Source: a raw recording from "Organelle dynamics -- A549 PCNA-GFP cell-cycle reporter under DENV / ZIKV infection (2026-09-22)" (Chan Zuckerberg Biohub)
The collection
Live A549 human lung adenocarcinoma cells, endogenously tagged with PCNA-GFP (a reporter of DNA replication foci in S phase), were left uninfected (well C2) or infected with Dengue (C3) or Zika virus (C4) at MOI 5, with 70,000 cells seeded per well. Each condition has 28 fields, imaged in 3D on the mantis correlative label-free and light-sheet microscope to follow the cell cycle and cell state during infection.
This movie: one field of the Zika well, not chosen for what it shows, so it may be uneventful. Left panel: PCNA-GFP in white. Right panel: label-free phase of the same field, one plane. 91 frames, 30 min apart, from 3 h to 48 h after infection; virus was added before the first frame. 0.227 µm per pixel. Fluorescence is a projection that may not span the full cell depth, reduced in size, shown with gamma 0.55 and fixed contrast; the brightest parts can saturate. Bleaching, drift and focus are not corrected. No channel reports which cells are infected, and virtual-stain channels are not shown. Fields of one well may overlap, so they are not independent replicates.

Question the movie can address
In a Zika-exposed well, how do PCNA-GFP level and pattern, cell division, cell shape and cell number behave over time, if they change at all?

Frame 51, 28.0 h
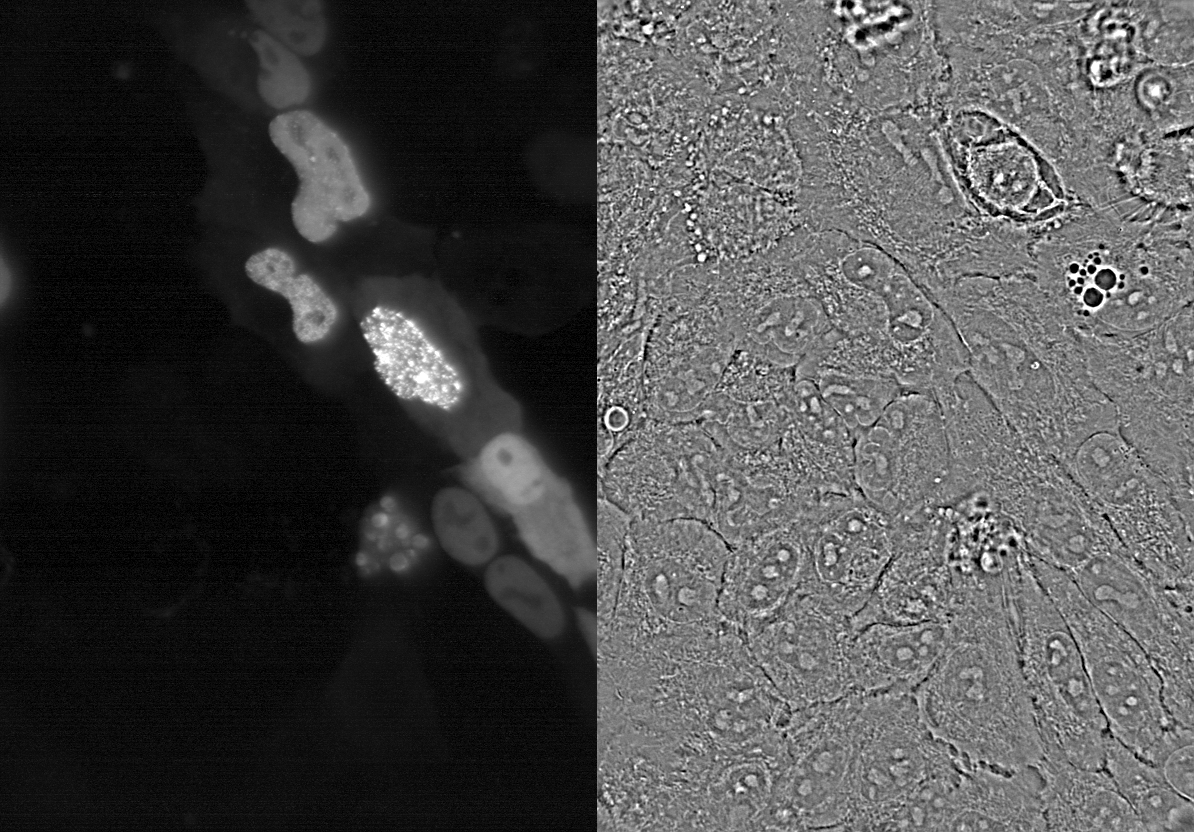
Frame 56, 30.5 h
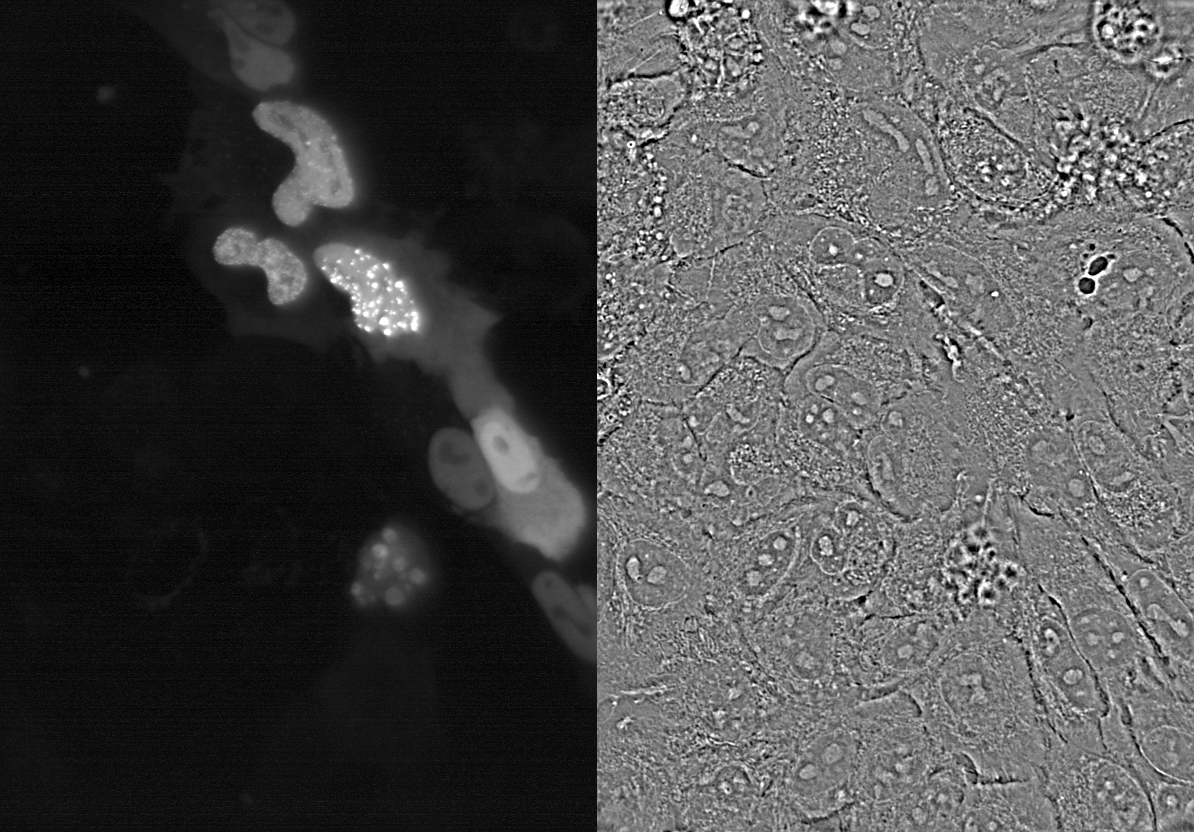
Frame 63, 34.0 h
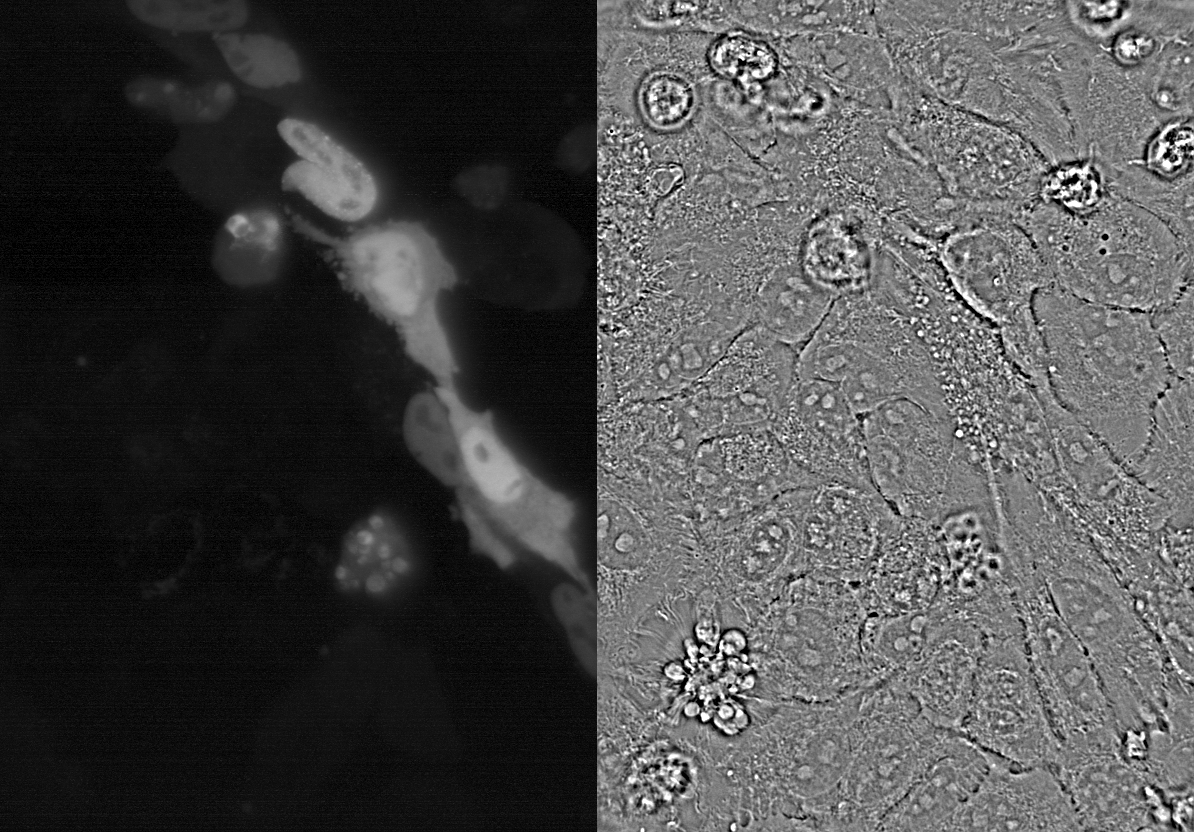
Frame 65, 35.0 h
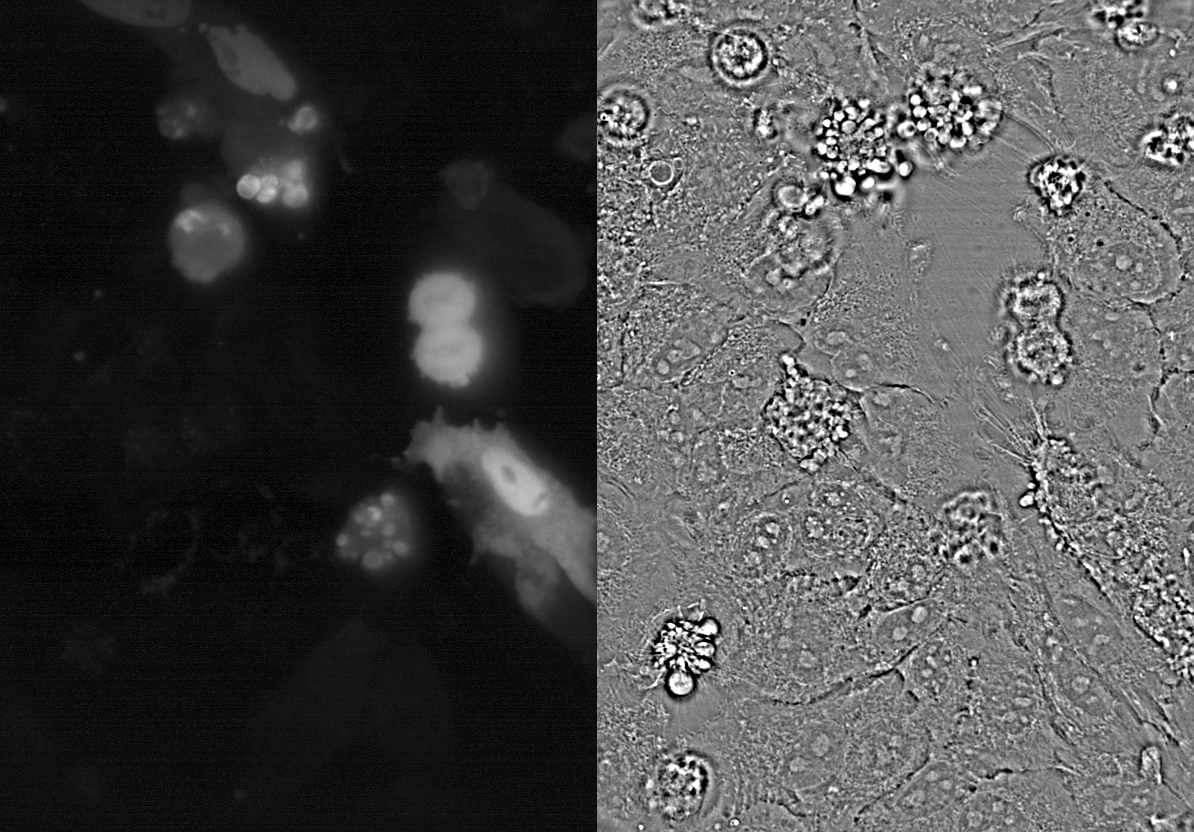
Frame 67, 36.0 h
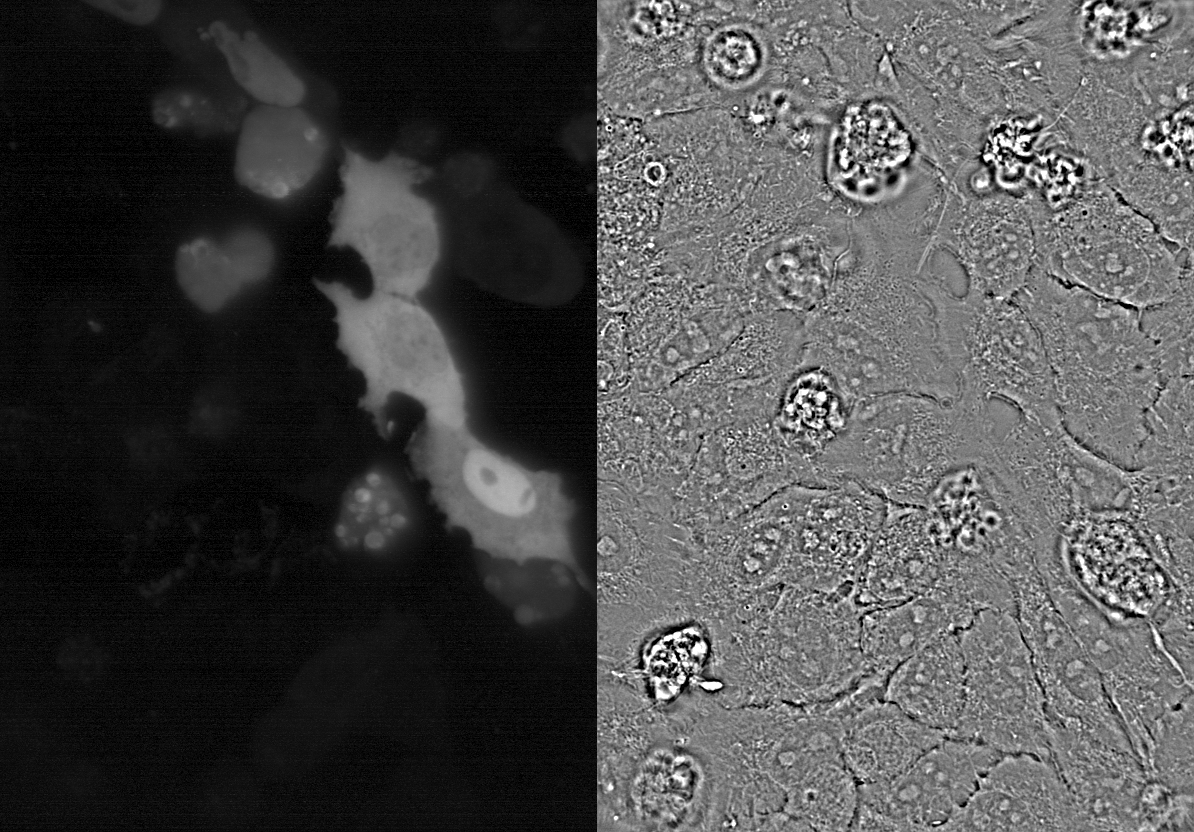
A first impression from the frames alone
PCNA spreads into the cytoplasm over at least an hour before mitosis while the nuclear outline and nucleoli persist. At 31 h the clamp is clearly nuclear. The cytoplasm is brighter at 32.5 h, and at 33.5-34 h the nucleus is only modestly brighter than the cytoplasm, though its outline and nucleoli remain and the cell has a ragged, retracting edge. Rounding follows by 34.5 h. In the lower-middle cell at 7-7.5 h, the change from intact nucleus to full release took one frame. Established: envelope breakdown normally equalises soluble nuclear protein within minutes. Inference: permeability or import was already altered before division, which would place the daughters' defect upstream of mitosis. Cell retraction thickens the cytoplasm and could exaggerate the effect, and a slow prophase is possible.

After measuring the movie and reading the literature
One nucleus leaks slowly before dividing
In one cell of a Zika-exposed well (1 of 14 divisions there, 0 of 11 in uninfected cells), a replication protein seeped from a still-visible nucleus into the cell body for about 1.5 to 2 hours before division; the cause is unknown.

The claim kept is about 1 cell. Tests of cause could not be run: there is no lamin, chromatin, import or infection marker, and only a projection.

PCNA-GFP is nuclear in interphase and spreads when the envelope opens for mitosis. In one lobed-nucleus cell of this Zika-exposed well the spread was slow. After the last replication foci vanished at about 31 h, the nucleus stayed bright until 32 h. The nuclear-to-cytoplasmic ratio then went 4.4, 2.4, 2.0, 1.8 in successive half-hour frames before rounding at 34.5 h and division. The nuclear outline and nucleoli remained visible for most of this.

Could projection or thickening produce it? Not the main phase: to 33.5 h, summed nuclear signal halved while the whole-cell sum fell about 14% from its peak, the footprint hardly changed, and a neighbour nucleus was steady. Nothing saturated at f57-64, and no repeat or large drift was found. From 34 h it could contribute: totals drop to 2483 at f65 and then rise, and nuclear share rises again at f63.

I viewed 24 other mitoses, 11 uninfected and 13 in the Zika well. Most went from intact nucleus to even fluorescence between consecutive frames. M11 (uninfected) and K (Zika) were caught in one intermediate frame. Thirteen were measured, and all had ratios of about 10 or more in the last intact frame, although G drifted from 19 to 10. Thus the multi-frame leak is 1 of 14 in the Zika well and 0 of 11 uninfected: no evidence for a virus effect. Cell M, at the same hour, released normally.

The first reader is right that the change preceded division. Whether it explains the daughters is open. The cell was unusual well before: ratio 3.5-5.7 in G1 and early S, recovery in S, and a slow cytoplasmic rise from about 29 h with foci still present. Its daughters' nuclei look no brighter than cytoplasm through 48 h. So a cell-specific import weakness is almost as likely as a slow prophase.

The nearest opened paper, PMC8823707, shows barrier loss in prophase before lamin disassembly, over minutes. Only the duration, in one cell, is new. Zika reduces nucleoporins (PMC7354628), which makes a viral route plausible but untested. The record has no paper, and limited open searches found no match.

Deciding test: lamin or import reporter plus infection marker, with all tagged mitoses in the 28 fields per well aligned on metaphase.

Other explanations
(1) Pre-existing import or envelope weakness in this cell, later visible in its daughters (about 40%). FOR: N/C 3.5-5.7 in G1 and early S; late-S cytoplasmic rise; daughters' nuclei look no brighter than cytoplasm through 48 h (by eye). AGAINST: N/C recovered to 10 or more in S phase; early daughter ratios overlap with others (index 0.87-1.22; M4 uninfected 0.91; H 1.05; G 1.35).
(2) The same caused by Zika (about 10%, included in 1). FOR: nucleoporin loss in infected cells (PMC7354628). AGAINST: infection of this cell unknown; 13 of 14 Zika-well mitoses lack it; cell M released normally at the same hour.
(3) Thickening, focus or projection only (about 5%). FOR: total signal is poorly conserved from f63. AGAINST: at f57-62 the footprint hardly changes, nuclear sum halves, total falls about 14%, neighbour is stable.
(4) Interphase rupture, photodamage or sublethal damage followed by division (about 10%). FOR: tagged neighbours die at 33-35 h. AGAINST: no visible bleb; two daughters survive over 12 h.

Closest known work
Nearest opened: PMC8823707 (passages), DT40 cells lose barrier function early in prophase with the lamina still continuous. Same: leak before envelope disassembly. Differs, and what is left as new: 1.5-2 h instead of minutes, in one A549 cell of a Zika-exposed well.
PMC7354628 (opened, passages): Zika and dengue alter nucleoporins (Nup98 down 81% at 24 h of Zika). Differs: no mitotic entry or PCNA in the passages read.
PMC9093132 (opened, passages): Zika triggers unscheduled mitotic entry and mitotic catastrophe in neural progenitors. Differs: no slow leak in the passages read.
PMC11962124 (not opened, abstract opening): PLK1-inhibited cells stay for hours in a prophase-like state. Possibly the same kind of slow entry; drug-induced, and leakage unchecked.
PMC9287670 (not opened, abstract opening): Zika displaces FOXG1 from nuclei; one transcription factor, not tied to division.

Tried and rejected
Thickness-only account: rejected for 31-33.5 h, not for 34-34.5 h. Exposure, saturation, drift, repeated frames: rejected. Slow prophase as a habit of this line: not seen in 11 uninfected mitoses, though M11 has one intermediate frame. Early daughter N/C as proof of a defect: rejected, overlaps with other cells. Two ROI mistakes in a check were corrected in a check: M1 f64 (cytoplasm 0.122 was the nuclear edge; corrected about 0.004-0.013 against 0.27) and M5 f36 (corrected 0.012-0.028 against 0.31). Very dim cytoplasm makes the comparison ratios imprecise; only their order is used. Weak comparison cells: N has one frame before release; E, M3 and M7 are cut by the field edge; 11 of 24 comparisons are by eye only. My first submission wrote 23 other cells; the count is 24.

